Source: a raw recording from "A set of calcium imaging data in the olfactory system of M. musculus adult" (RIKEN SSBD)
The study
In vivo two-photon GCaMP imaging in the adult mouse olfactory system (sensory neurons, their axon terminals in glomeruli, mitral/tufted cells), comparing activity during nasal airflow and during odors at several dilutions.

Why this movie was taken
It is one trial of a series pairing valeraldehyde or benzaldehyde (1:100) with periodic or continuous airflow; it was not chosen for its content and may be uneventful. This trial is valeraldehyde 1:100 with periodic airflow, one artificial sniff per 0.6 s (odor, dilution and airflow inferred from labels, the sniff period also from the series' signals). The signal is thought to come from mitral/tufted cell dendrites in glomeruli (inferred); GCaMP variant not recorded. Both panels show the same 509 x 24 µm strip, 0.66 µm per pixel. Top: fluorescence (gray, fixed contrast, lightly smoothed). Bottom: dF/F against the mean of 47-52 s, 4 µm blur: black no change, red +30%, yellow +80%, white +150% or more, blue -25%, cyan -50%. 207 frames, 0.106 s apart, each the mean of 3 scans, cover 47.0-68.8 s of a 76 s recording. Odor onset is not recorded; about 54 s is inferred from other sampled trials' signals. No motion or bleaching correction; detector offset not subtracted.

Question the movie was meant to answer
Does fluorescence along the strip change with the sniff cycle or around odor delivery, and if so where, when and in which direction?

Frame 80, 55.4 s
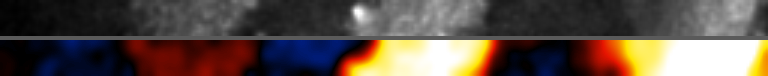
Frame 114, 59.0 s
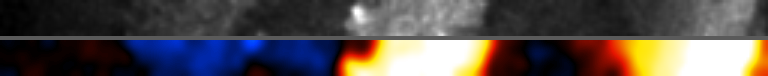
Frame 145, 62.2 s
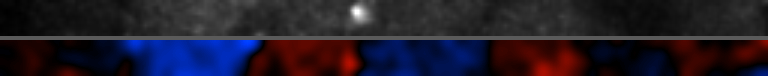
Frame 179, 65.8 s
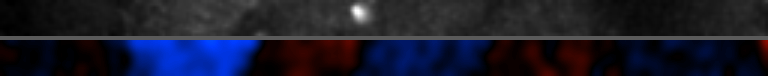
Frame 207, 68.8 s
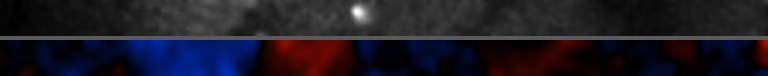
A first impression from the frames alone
Airflow-driven glomerulus is boosted by the first odor sniff, then loses its peaks sniff by sniff and stays depressed long after odor. Seen: before odor it swings from about +20-25% to about -33% each 0.6 s. The first odor sniff reaches about +30%. Peaks then shrink over about four sniffs to below the mean, while troughs stay near -33%. More than 8 s after the last odor pulse the peaks reach only about +4-8%. Inference: its sensory neurons may detect valeraldehyde weakly, adapt, and lose airflow sensitivity with it, which would mean odor and airflow share an adapting step. Rivals are long-lasting inhibition, receptor antagonism and slow movement in depth. The pinned troughs suggest calcium reaches a floor between sniffs, so only the volley weakens. Simple bleaching should scale peak and trough together and would not partly reverse.

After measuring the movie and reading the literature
Odor leaves an airflow-driven glomerulus weakened for seconds
In one spot of the mouse olfactory bulb that normally pulses with every puff of air through the nose, a six-second odor first boosts the pulse slightly, then halves it within several sniffs, and about eight seconds after the odor has gone the pulse is still only about three-quarters of normal, in two of two trials.

Untested first: there is no blank-air trial, only dendrites were imaged, and no drugs were used, so the cause stays open. The counts are one glomerulus, one field, two valeraldehyde/periodic trials.

What is seen. This glomerulus pulses with every artificial sniff before odor. Valeraldehyde makes the first pulse slightly larger, then peaks fall below the pre-odor mean within about six sniffs. Sniff-locked amplitude halves and is about 74% of normal some 8 s after odor, in 2 of 2 trials. Odor starts 0.53 s later in the replicate and the loss moves with it. Pre-odor pulses are stable. The first clean sniff partly recovers and a second dip follows, also in 2 of 2.

Could processing make it? Averaging three scans lowers the rhythm by a constant 5% and cannot create a change over time. The strip is a single plane without motion correction, but nearly every patch pixel loses amplitude, texture persists and a bright reference body is stable. The excerpt ends before full recovery, so the 12-13 s time constant is an extrapolation. Other regions keep their airflow rhythm.

What it means. The first reader's guess that valeraldehyde is weakly detected here is borne out: under continuous flow it excites this glomerulus by about 139%, with declining pulses. Benzaldehyde excites it too and then depresses it more deeply. That supports adaptation of its own input, but several measurements go against a simple version. Across 24 region-trials, excitation does not predict later depression (Spearman -0.10). Regions driven much harder by valeraldehyde recover to about 85-101%. Strong excitation under continuous flow leaves the baseline almost unchanged. After benzaldehyde, two excited regions respond more strongly than before, and several rhythms, including this glomerulus's, come back phase-shifted by 75-145 degrees, so residual odor or a changed circuit state is possible there. The six region-trials left low are those whose signal had collapsed during odor, which fits adaptation or lasting local inhibition alike. I put adaptation at about 40% and inhibition at 35%.

The calcium-floor account of the troughs is not supported: benzaldehyde drives this glomerulus lower.

Literature. Peripheral habituation of glomerular odor responses is published (PMC4585128), as is airflow-driven activity (PMC7378796 and PMC3027679). What remains is the narrow point that a 6 s odor weakens later clean-air pulses in the same glomerulus. The probable source paper (Iwata 2017) could not be read and may plot these trials.

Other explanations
1. Lasting inhibition within or onto this glomerulus (periglomerular, short-axon or presynaptic), about 35%. For: immediate neighbour mildly suppressed without excitation during valeraldehyde in 2 of 2 trials; rebound at offset; phase delay; little relation between own excitation and depression. Against: the neighbour's suppression ends at offset (+5 to +8%), while this glomerulus stays low; inhibition would need to last over 8 s and be local.

2. Receptor antagonism or lingering odor, about 15%. For: after benzaldehyde, large phase-shifted sniff responses persist for seconds in two regions, which residual odor could cause. Against for valeraldehyde: it is an agonist here (84), and the two sensitive regions fall from +330% and +130% to within about 13% of baseline by 7-8 s after onset, though small residues (right region +7 to +10%) remain briefly.

3. Altered nasal flow, breathing or mucosa, about 5%. Against: neighbour amplitude 16 -> 16-19%, left edge 19-21 -> 20%, middle 11-13 -> 11-12% at the end.

4. Depth movement, bleaching or processing, about 5%. See full report; a small focus change is not excluded (two dim regions drift by -7 to +8%).

5. The first reader's calcium-floor account of the troughs is not supported: scaled for the roughly 1.5x brightness difference between trial sets, benzaldehyde takes this glomerulus to about 0.063, against valeraldehyde troughs of 0.108. The scaling assumes the difference is instrument gain.

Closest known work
Nearest opened: PMC4585128. 30 s of odor lowers later glomerular odor responses in GCaMP2 mice to about 70% at 1 min, with recovery by 6 min; it cross-habituates to similar odors, spares responses to olfactory nerve stimulation, and is attributed to peripheral adaptation. Same: odor-induced, lasting, glomerular loss of a later response. What is left as new: the test stimulus is clean airflow, the odor lasts 6 s, and the loss is followed sniff by sniff in one glomerulus.

PMC7378796 (opened): sniff-locking of sensory and mitral/tufted neurons without odor, partly attributed to mechanosensation. No odor-induced loss in the passages read.

PMC3027679 (opened): airflow drives respiration-locked mitral/tufted activity in rats; continuous flow removes it. No odor after-effect in the passages read.

PMC8691435 (opened): honey bee, air and odor responses superimpose; cites odorant receptors as the basis of mammalian mechanosensation.

PMC11908152 (opened): concentration-dependent suppression of mitral/tufted glomeruli; no airflow test seen.

PMC4672005, PMC3610170, PMC12236928, PMC8127944 (opened): adaptation across sniffs, awake dynamics, inhibition by earlier glomeruli, plume responses; no loss of a clean-air volley in the passages read.

PMC2227320, PMC4299258, PMC3761593: not available.

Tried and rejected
Withdrawn after counting: my earlier statement that lasting depression follows a glomerulus's own excitation (no correlation across 24 region-trials). Narrowed: benzaldehyde 'recovery' is no longer used as recovery of the airflow response, because its phase changed. Rejected as main causes: drift, depth, bleaching, saturation. Peak aliasing at about 5.6 samples per sniff: harmonic fits agree with interpolated peaks. Averaging of 3 scans: lowers a 0.6 s rhythm by a constant 5%. Pre-odor run-down: slopes near zero. Weaker airflow: other regions keep their amplitude. Calcium floor at troughs: contradicted. The refuter 'disappears in the core' fails; core and whole patch agree. The blank-air refuter could not be tested.

